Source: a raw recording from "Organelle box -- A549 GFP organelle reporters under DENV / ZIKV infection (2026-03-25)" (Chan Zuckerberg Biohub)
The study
Live human lung adenocarcinoma A549 cells, each well carrying one GFP-tagged marker (NPM1, H2BC21, ACTB, SLC3A2 or G3BP1), were imaged in 3D every 6 h on a spinning-disk confocal, in two uninfected wells, one Dengue-infected well and one Zika-infected well per marker.

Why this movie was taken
It is one of 9 Zika fields (well D2) with the H2BC21 marker; 9 Dengue fields (C2) and 16 uninfected fields (A2, B2) share its layout and fixed contrast. It was not chosen for its content and may be uneventful. Left: GFP-H2BC21, marking chromatin, a maximum projection that may not span the whole cell depth, shown with gamma 0.7; the brightest parts can saturate. Right: label-free phase reconstructed from brightfield, one plane. Scale 0.353 µm per pixel. Four frames, at 0, 6, 12 and 18 h after the first; filming began a few hours after virus was added, exact delay and dose not given. No channel shows which cells are infected. Cells can move, divide or detach unseen between frames. Bleaching, drift and focus are uncorrected. Fields of one well may overlap and are not independent replicates.

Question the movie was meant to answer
Do the number, shape, brightness or chromatin texture of nuclei, or the look of the cells in phase, change over 18 h in a Zika-exposed well, and does any change differ from uninfected fields?

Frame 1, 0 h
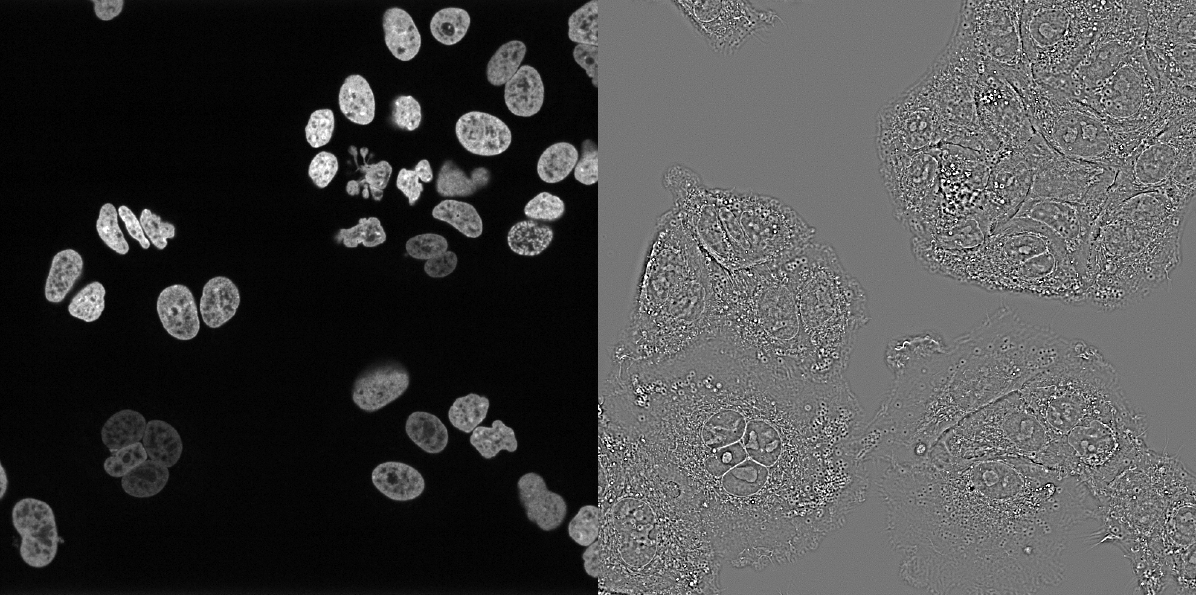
These A549 cells grow as flat epithelial islands, and GFP-H2BC21, a core histone H2B, is built into their nucleosomes, so its signal maps chromatin while nucleoli appear as dark holes. Zika is an RNA virus that, in other work, copies its genome on remodelled ER membranes in the cytoplasm [PMC6971992]. Any nuclear change would therefore probably be indirect, through crowding by swollen membranes, stress, cell-cycle disturbance or death.

Most of the roughly 44 nuclei are in interphase, with smooth oval outlines and mottled chromatin, and the cells are well spread, with no widespread rounding. One nucleus at the right of the upper island has coarse, evenly scattered chromatin clumps, possibly early prophase. Several nuclei are already abnormal. One extends stalked chromatin buds exactly where phase shows a cytoplasm packed with vesicles or droplets, which may be deforming it, though a faulty earlier division could also leave such buds. Others are lobed or notched. One very large cell holds four closely pressed, dim nuclei, probably after failed cytokinesis or fusion; their weak signal may reflect lower reporter expression.

Aneuploid cancer lines often show such defects without virus, and filming began hours after exposure, so this is a baseline, not evidence of infection.

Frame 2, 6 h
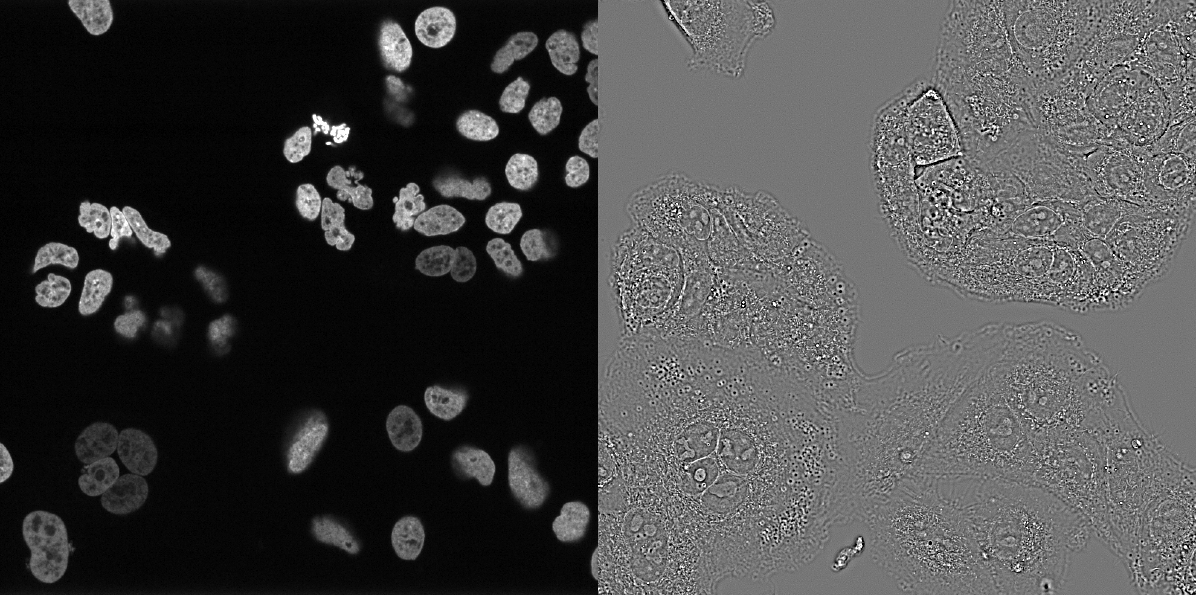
The culture is proliferating, as expected of an A549 line that keeps cycling: nuclei in the field rise from about 44 to about 53, though some may have crept in across the edges. In the left island they rise from about seven to ten, and four small, dim, blurred ones now lie near the place of two large ovals, probably daughters of unseen mitoses sitting partly outside the projected depth. Three nuclei also occupy the area of the suspected prophase nucleus and its neighbour, which fits that cell having divided, though six-hour gaps prevent tracing it. The cells are spreading too, and the two lower sheets have closed the narrow gap between them.

At the left edge of the upper island, a cell has packed its H2B-labelled chromatin into very bright, irregular clumps, and phase shows it thick and sharply bordered. Prometaphase with unaligned chromosomes seems likelier than apoptosis, since the cell is not visibly blebbing, but one frame cannot decide.

The budded nucleus survives with its buds drawn closer, so the defect is not rapidly lethal; the four-nucleus cell remains in interphase. Several lobed nuclei persist, but nothing here points specifically to Zika.

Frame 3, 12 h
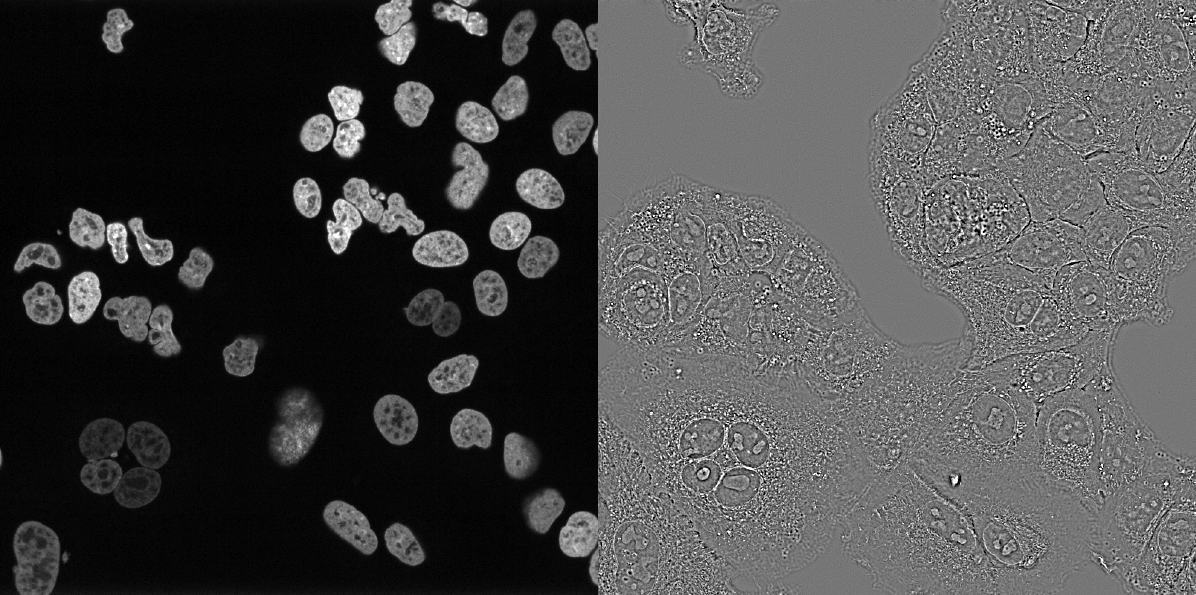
The bright clumped cell at the edge of the upper island probably finished mitosis: its condensed chromatin is gone, and two bright, interphase-like nuclei lie side by side there, next to the former neighbour. This supports prometaphase over apoptosis, although the division itself fell between frames.

The epithelium is also still spreading. The upper island now touches the lower sheet, closing the gap, so motility and adhesion persist. In the left island the count holds near ten, and the formerly blurred nuclei are now sharper but partly lobed; their earlier dimness was largely a matter of depth. Across the field the nuclear number is nearly level, at about 54.

Chromatin deformation continues at the vesicle-packed cytoplasm, whose vesicles overlie and lie between three misshapen nuclei: one with fewer visible buds, one notched, and one changed from knobbly to branched. A single sharp outline about 39 µm across now encloses all three in phase, so they probably share one multinucleate cell, though piled-up cells could look alike. The vesicles may press on the nuclei, but an inherited mitotic defect would also fit. Zika can cause vacuolation in other work [PMC6971992], but this defect was already present at 0 h and is local. The four-nucleus cell persists, and no widespread death is visible.

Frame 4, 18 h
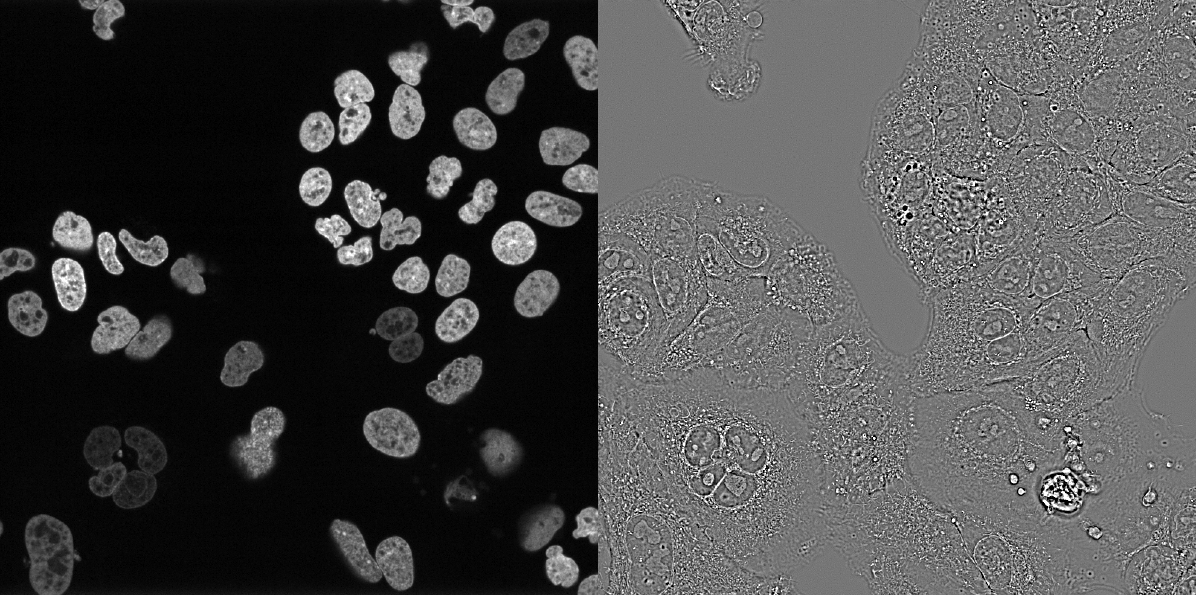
At least one cell has probably died while most of its neighbours stay healthy. In the lower-right sheet, phase shows a shrunken, coarsely textured body surrounded by small vesicles, matching a dim, irregular remnant of H2B signal. This suggests late apoptosis or its debris; a nearby notched nucleus is no longer identifiable and may be the source, though a dead cell could also have drifted in. In other work wild-type A549 cells kept their confluency through six days of low-dose Zika [PMC7349056], so one early death says little about infection.

In the upper island, one large oval nucleus has apparently given way to two smaller ovals, consistent with an unseen division. A large indented nucleus has been replaced by two lobed ones, through division or the parting of overlapping nuclei. The total, about 55, has barely risen.

At the vesicle-packed cytoplasm, the presumed budded nucleus has rounded to a nearly smooth oval with only a few small buds, although vesicles still overlie it, so their pressure alone does not explain the buds. Two small lobed bodies lie where the notched nucleus was, through division, fragmentation or separation of overlapping nuclei. Conspicuous vacuoles now surround a nucleus at the adjacent island edge, though whether the two are linked is unknown.

The four-nucleus cell survives, but its mean H2B signal is about 30% below its 0 h level while the typical nucleus is unchanged. Bleaching without replacement by new histone, nuclear flattening or lower expression could each explain this.

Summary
A549 cells live as spreading, dividing epithelial islands, and tagged H2B in their nucleosomes reports interphase texture, mitotic condensation and nuclear damage. At 0 h most nuclei were oval with mottled chromatin, but budded, lobed and multinucleate ones were already present. By 6 h nuclei had risen from about 44 to 53, and one cell at the upper island's edge held bright, condensed chromatin. By 12 h two interphase-like nuclei lay there, so it had probably completed mitosis, and the upper island had met the lower sheet. By 18 h another nuclear pair suggested a further unseen division, while a shrunken body with vesicles and dim chromatin in the lower-right sheet suggested one death. Nuclear number stayed near 54 to 55 after 6 h, so most of the net gain came early, with migration across the field edge contributing. At the vesicle-packed cytoplasm some nuclei stayed misshapen, while the budded one apparently became nearly oval.

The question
The movie answers partly. Within this field, nuclear number rises by about a quarter, mostly by 6 h, and the sheets become more confluent. Shapes vary without a clear trend, chromatin stays mostly mottled interphase, and the brightness of the typical nucleus changes by less than about 5%; the local brightening at 6 h fits mitosis. Nuclei look smaller and often blurred at 6 h, but uninfected fields show the same dip, which points to focus or handling rather than virus. In phase, the vesicle-packed region persists, a neighbouring cell has conspicuous vacuoles at 18 h, and one probable death appears.

Three uninfected fields also contain lobed nuclei, dim paired or clustered nuclei and vesicle-rich cells, and one develops stalked chromatin buds and fragmented nuclei more extensive than any here. These defects are therefore not specific to Zika. By an automated count, nuclei roughly doubled in those uninfected fields and rose about 1.4 to 1.7-fold in three Zika fields, but the Zika fields began more crowded, fragmented nuclei inflate the count, and fields of one well are not independent. That difference cannot be assigned to infection, and infected cells are unmarked. Nothing here demonstrates a Zika effect.

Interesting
First, the four-nucleus cell and a pair of dim, adjoining nuclei in the upper island keep their nuclear numbers throughout and lose about 30% of their mean H2B signal by 18 h, while the typical nucleus does not. Non-dividing cells may bleach without replacing tagged histone, or their nuclei may flatten. Persistence and fading are clear; arrest is a moderate guess, and the pair may be two cells. Membrane, p21 and EdU labelling, with 3D totals and an unexposed-to-light control, would test this.

Second, a large bilobed nucleus at the lower left keeps a small chromatin body at its margin throughout, suggesting a stable bud or micronucleus, while its projected area grows by about 29% and its mean signal falls by about 43%. I am fairly confident of the body, not its origin. Lamin and cGAS staining, with 3D stacks, could show whether it is connected or ruptured.

Third, misshapen nuclei accompany the vesicle-packed region, suggesting mechanical deformation, yet the presumed budded nucleus smooths while vesicles still overlie it, and other lobed nuclei lie away from vesicles. Pressure is thus a weak explanation; inherited mitotic defects fit at least as well. Staining for lipid, lysosomes, membranes and viral antigen, with imaging every few minutes, would separate these possibilities.

